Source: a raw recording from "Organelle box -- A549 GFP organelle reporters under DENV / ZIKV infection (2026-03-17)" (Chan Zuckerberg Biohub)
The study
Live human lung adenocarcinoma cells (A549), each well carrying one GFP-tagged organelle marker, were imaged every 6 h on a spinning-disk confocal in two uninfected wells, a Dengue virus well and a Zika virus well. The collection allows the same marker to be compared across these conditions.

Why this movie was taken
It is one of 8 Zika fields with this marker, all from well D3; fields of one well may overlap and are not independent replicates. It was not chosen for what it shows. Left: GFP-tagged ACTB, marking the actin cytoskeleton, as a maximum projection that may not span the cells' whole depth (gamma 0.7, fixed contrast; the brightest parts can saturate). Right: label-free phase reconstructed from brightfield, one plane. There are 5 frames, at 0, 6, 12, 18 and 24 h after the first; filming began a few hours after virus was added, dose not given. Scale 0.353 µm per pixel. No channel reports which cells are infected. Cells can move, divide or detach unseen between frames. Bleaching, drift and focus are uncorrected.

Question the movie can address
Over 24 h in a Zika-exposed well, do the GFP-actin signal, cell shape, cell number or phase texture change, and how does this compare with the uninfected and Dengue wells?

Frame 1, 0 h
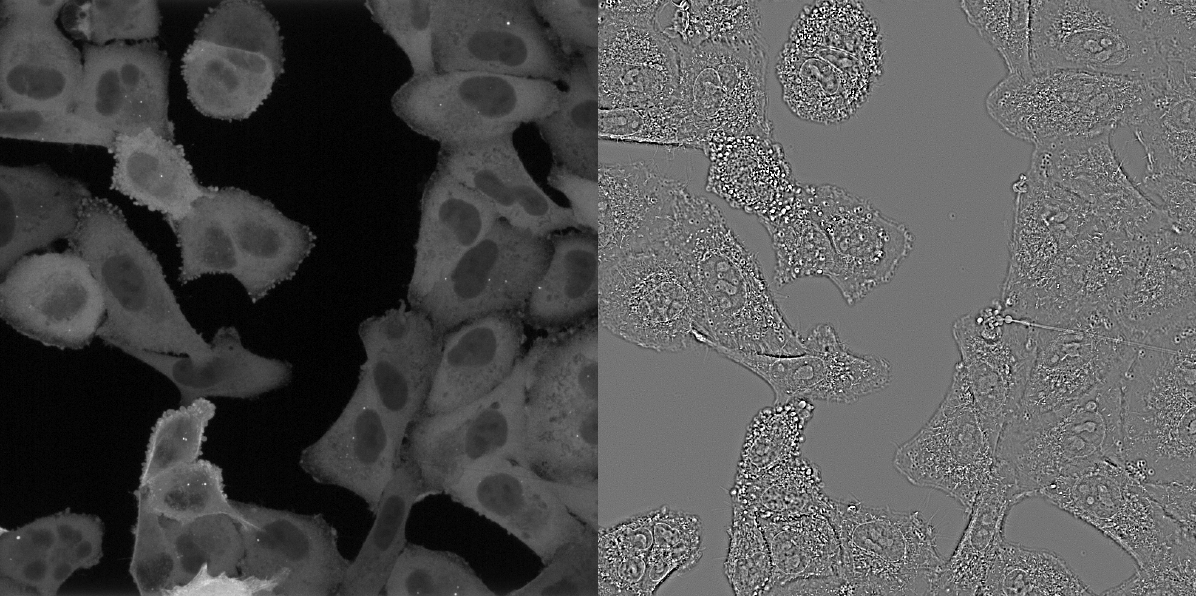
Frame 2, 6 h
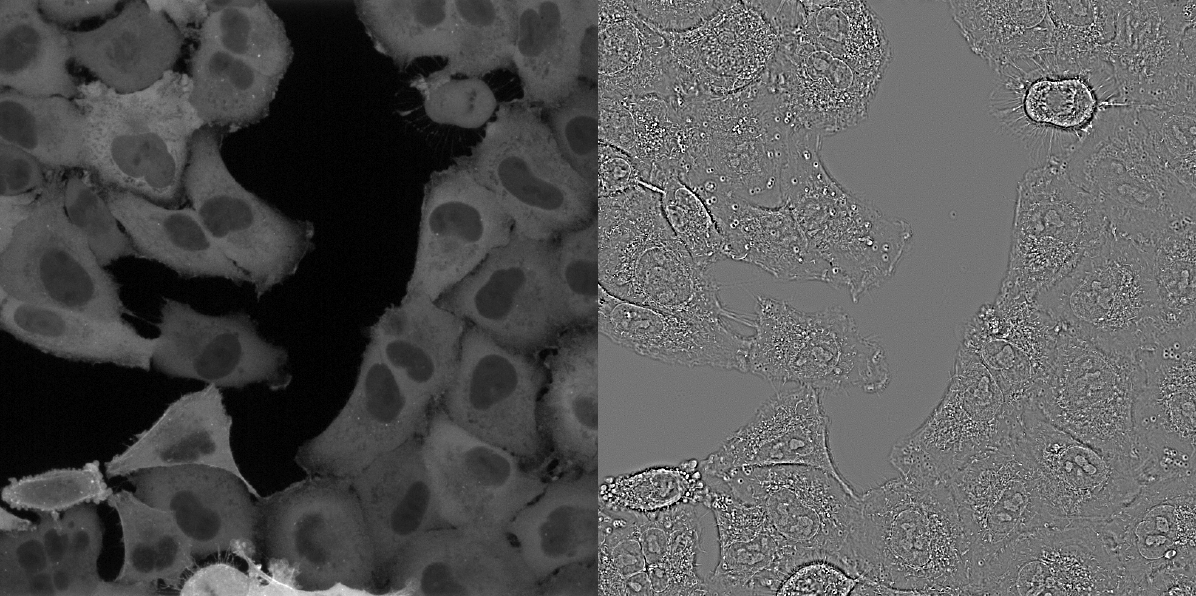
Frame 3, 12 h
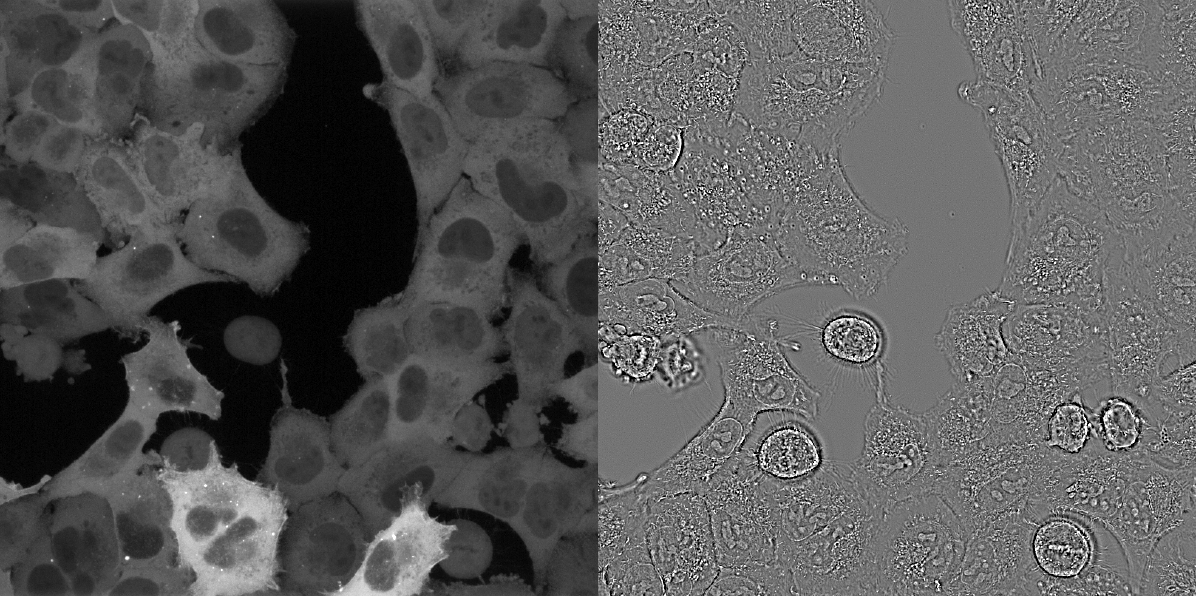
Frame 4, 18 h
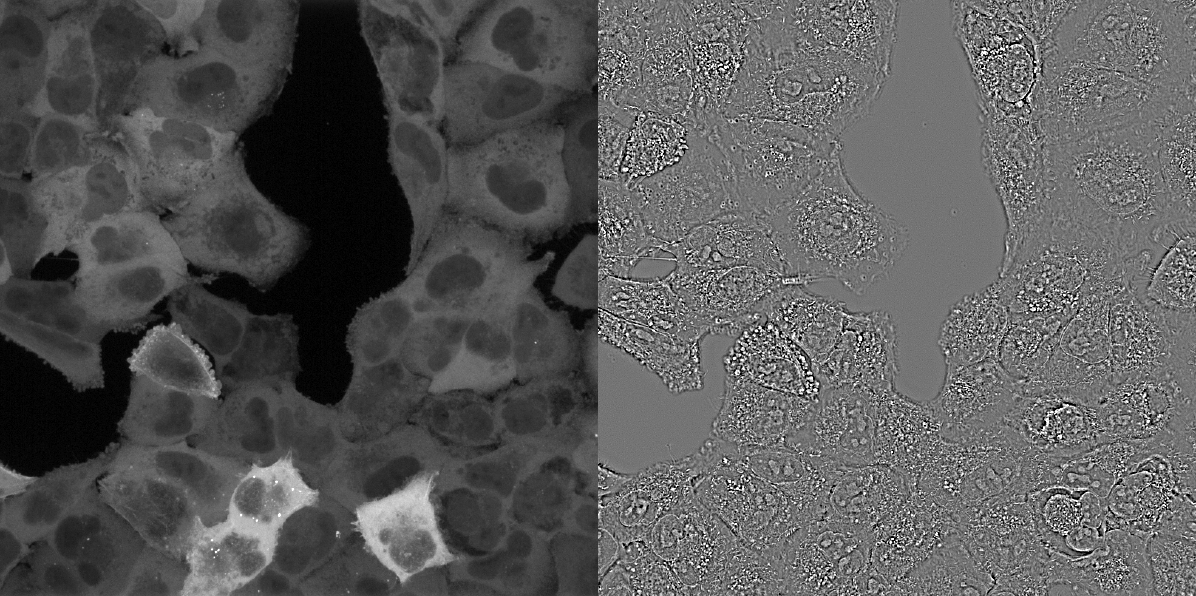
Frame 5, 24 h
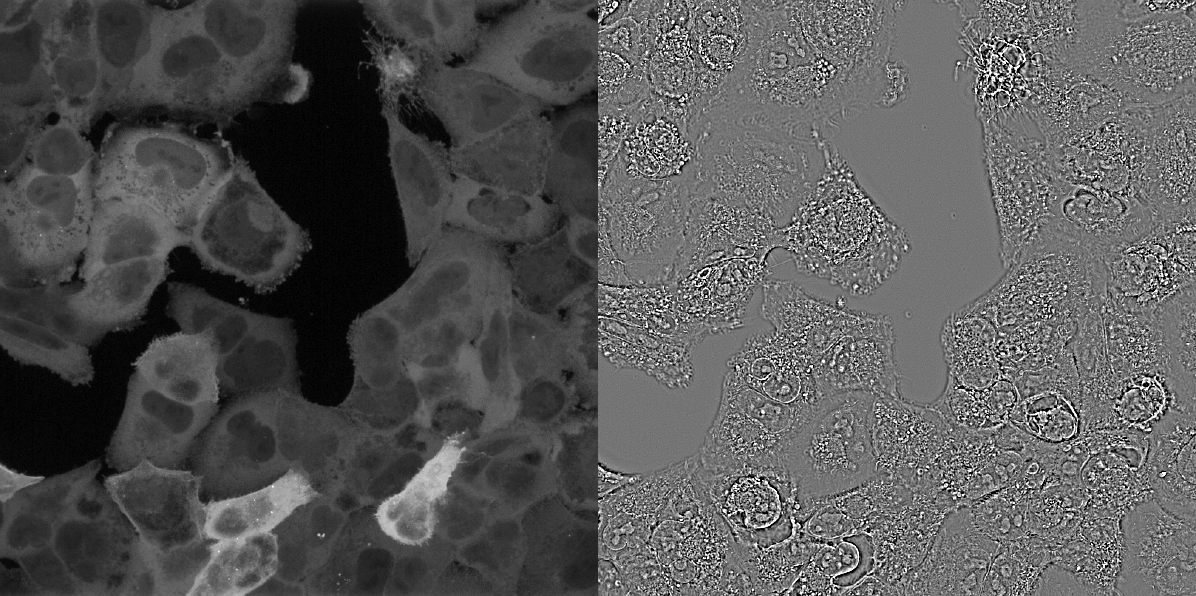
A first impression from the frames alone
Phase texture coarsens late across many attached cells, well beyond the one cell that collapses. Seen: granularity falls from 0 to 6 h, then rises until 24 h while most cells stay spread and joined. The earlier comparison measured a rise from 6 to 24 h of about 45% here and 40% in a second Zika field, against 10% in a Dengue field and 5% or a fall in uninfected fields. Inference: organelle or vacuole reorganisation may precede any shape change, making phase texture an earlier label-free sign of infection than rounding. Crowding, medium exhaustion and a focus difference between wells remain possible.

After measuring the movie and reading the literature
Zika-exposed cells look grainier by 24 hours
In lung cells from one Zika-exposed well, grainy contrast inside still-attached areas rose by 25-34% from 6 to 24 hours in 3 of 3 fields measured, and more weakly in 2 of 2 Dengue fields but in none of 3 uninfected fields, yet the grains did not get bigger, and no link to infection of single cells or early warning of collapse was shown.

Three tests that the infection reading needs could not be run: no antigen marker, no focus stack and no replicate well. A fourth, whether texture foretells collapse, was run weakly and came out negative.

What is seen: from 6 to 24 h the interiors of attached cells gain phase contrast in this field. Median tile texture goes from 29.8 to 42.3, and with rounded, haloed and crescent bodies masked from 29.0 to 38.8, with separate bootstrap intervals. The collapsing cell does not carry it. Two of three regions rise; the upper left does not, and the lower left only returns to its 0 h value.

The rise occurs in 3 of 3 Zika fields (25-34%; one identified by list order) and 2 of 2 Dengue fields (16-17%; one by list order, the other with overlapping intervals), and in 0 of 3 uninfected fields. That control is thin: uninfected1_1 loses focus and uninfected2_1 lacks a 24 h frame, leaving uninfected1_3, which is sharp, denser than the Zika field and flat at 28.

Several measurements narrow the claim. The texture does not coarsen: bands rise nearly together and autocorrelation hardly changes. The first reader's Zika-over-Dengue gap depends on starting at 6 h, the low point: from 0 h Zika rises 5-19%, with overlapping intervals in 2 of 3 fields, and Dengue 24%. ZIKV_2 ends below both Dengue fields and its interval overlaps uninfected1_3. Background noise is higher in main than in most other fields, so within-field change is the safer comparison.

Best explanation, inferred (about 60%): progressive cytopathic change in a subset of cells. The upper tail of texture grows most, granular cells lie beside smooth ones in one plane, and crescent gaps appear by eye. Organelle change, vacuoles and simple thickening are not separated; texture over nuclei also rises in main. Focus is the main rival (about 25%): phase is a single plane, and a slight synthetic blur removes a third of the signal. Projection and averaging cannot be the cause, since none enters the phase panel.

An earlier sign than shape change is not supported: 18 h texture does not clearly mark areas that collapse by 24 h (AUC 0.50-0.63 in 3 Zika fields); 1 of 11 Zika intervals was nominally positive, uncorrected. Crescents are already visible at 18 h in main. Cell movement weakens the test.

The nearest paper opened, PMC6249643, already shows optical granularity rising in live cells with other viruses; Zika morphological change in A549 from about 24 h is known (PMC9431523). Left as new is only a Zika/A549 case, from one well, with infection unmarked.

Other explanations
1. Focal plane differing by well or time (about 25% as main cause); the decisive test, a through-focus stack, is not available. For: one plane, no correction; uninfected1_1 drops 28.6 to 19.4 at 12 h with double edge fringes; 0.6 px synthetic blur cuts main frame 5 from 42.9 to 28.9 (this blur also removes camera noise, so it is only a rough emulation). Against: uninfected1_3 looks sharp and stays flat; smooth and granular cells share a plane. Steady background noise does not test focus. A plane passing into thicker cells is not excluded.
2. Crowding (about 5%). Against: cover 0.84-0.91 in main; uninfected1_3 stays near 28 while cover goes 0.86 to 0.97; DENV_4 (0.84 to 0.94) rises less. Local nuclear density was not reliably measured: segmentation misses many nuclei.
3. Medium exhaustion or light damage (about 5%). Against: the same schedule in uninfected wells gives no rise. A well-specific medium effect is untested.
4. Recovery after plating or handling: can explain the 0 to 6 h dip, also seen in uninfected1_3 (32.3 to 28.2); it inflates percentages based on 6 h.
5. Overt collapsing cells alone: rejected as sole cause (masked +34% in main), though the mask is imperfect.
6. Texture precedes shape change (the reader's inference): not supported. Still-attached areas at 18 h against high-contrast areas at 24 h: AUC 0.63 (p=0.08), 0.50, 0.53 in 3 Zika fields. Over all intervals, 1 of 11 testable in Zika was below p=0.05 (other3, 12 to 18 h, AUC 0.88, 15 sample points), uncorrected for multiple tests; uninfected1_3 also gave 0.84 (p=0.05) once. Cells move, so the test is weak. Crescents are already visible at 18 h in main.

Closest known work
Nearest opened: PMC6249643 (passages). Live label-free holo-tomography; refractive index gradient, used as an indicator of granularity, rises progressively with vaccinia, HSV and rhinovirus; in the vaccinia experiment uninfected cells stay largely constant over 8 h; it is called an indicator of early and late CPE. Differs in viruses, optics and known infection. What is left as new: only the virus/cell-line case (Zika, and more weakly Dengue, in A549), without an infection marker.
PMC9431523 (passages opened): Zika in A549; impedance declines from about 24 h after infection as cells round, detached by about 60 h. Same virus and line; population impedance, not texture.
PMC13288479 (passages opened): Zika replication vesicles asymmetric beside the nucleus in about 80% of infected A549 cells by 24 h. Possible substrate; fixed immunofluorescence.
PMC11166935 (passages opened): label-free organelle remodelling by SARS-CoV-2; different virus.
PMC13508796 (searched inside for Zika, dengue, flavivirus, A549, granular: no match): early virus responses by holographic tomography.
PMC7708840, PMC10754076 (not opened; abstracts): flavivirus reorganisation of ER, fluorescence.
PMC9555206, PMC7697661 (not opened; abstracts): Zika-induced vacuoles in neural progenitors.

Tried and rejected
Coarsening: essentially absent. Texture linked to dim GFP-actin: within-frame rank correlation goes from +0.44 to +0.07 in main and also falls in one Dengue field (0.38 to -0.05); no consistent negative link. Texture at 18 h predicting collapse at 24 h: null, weak. Nuclear footprint as internal control: not flat in main, segmentation incomplete. Edge fringes as focus gauge: confounded by debris and gap size. Positive controls: the masked map lights up visibly rounded cells and blur lowers the score. 
Could it come from the data handling? Phase is one plane, not a projection or average, and no GFP projection enters the texture score, so the maximum projection cannot produce it. Single-plane sampling could, if focus or cell height shifted. Clipping slightly lowers late contrast, if anything. 
Views of other3 and other5 failed: measured from disk, not inspected, identity by list order. The last search was refused. Tests that need other data and were not run: antigen staining, replicate wells, focus matching, single-cell tracking.

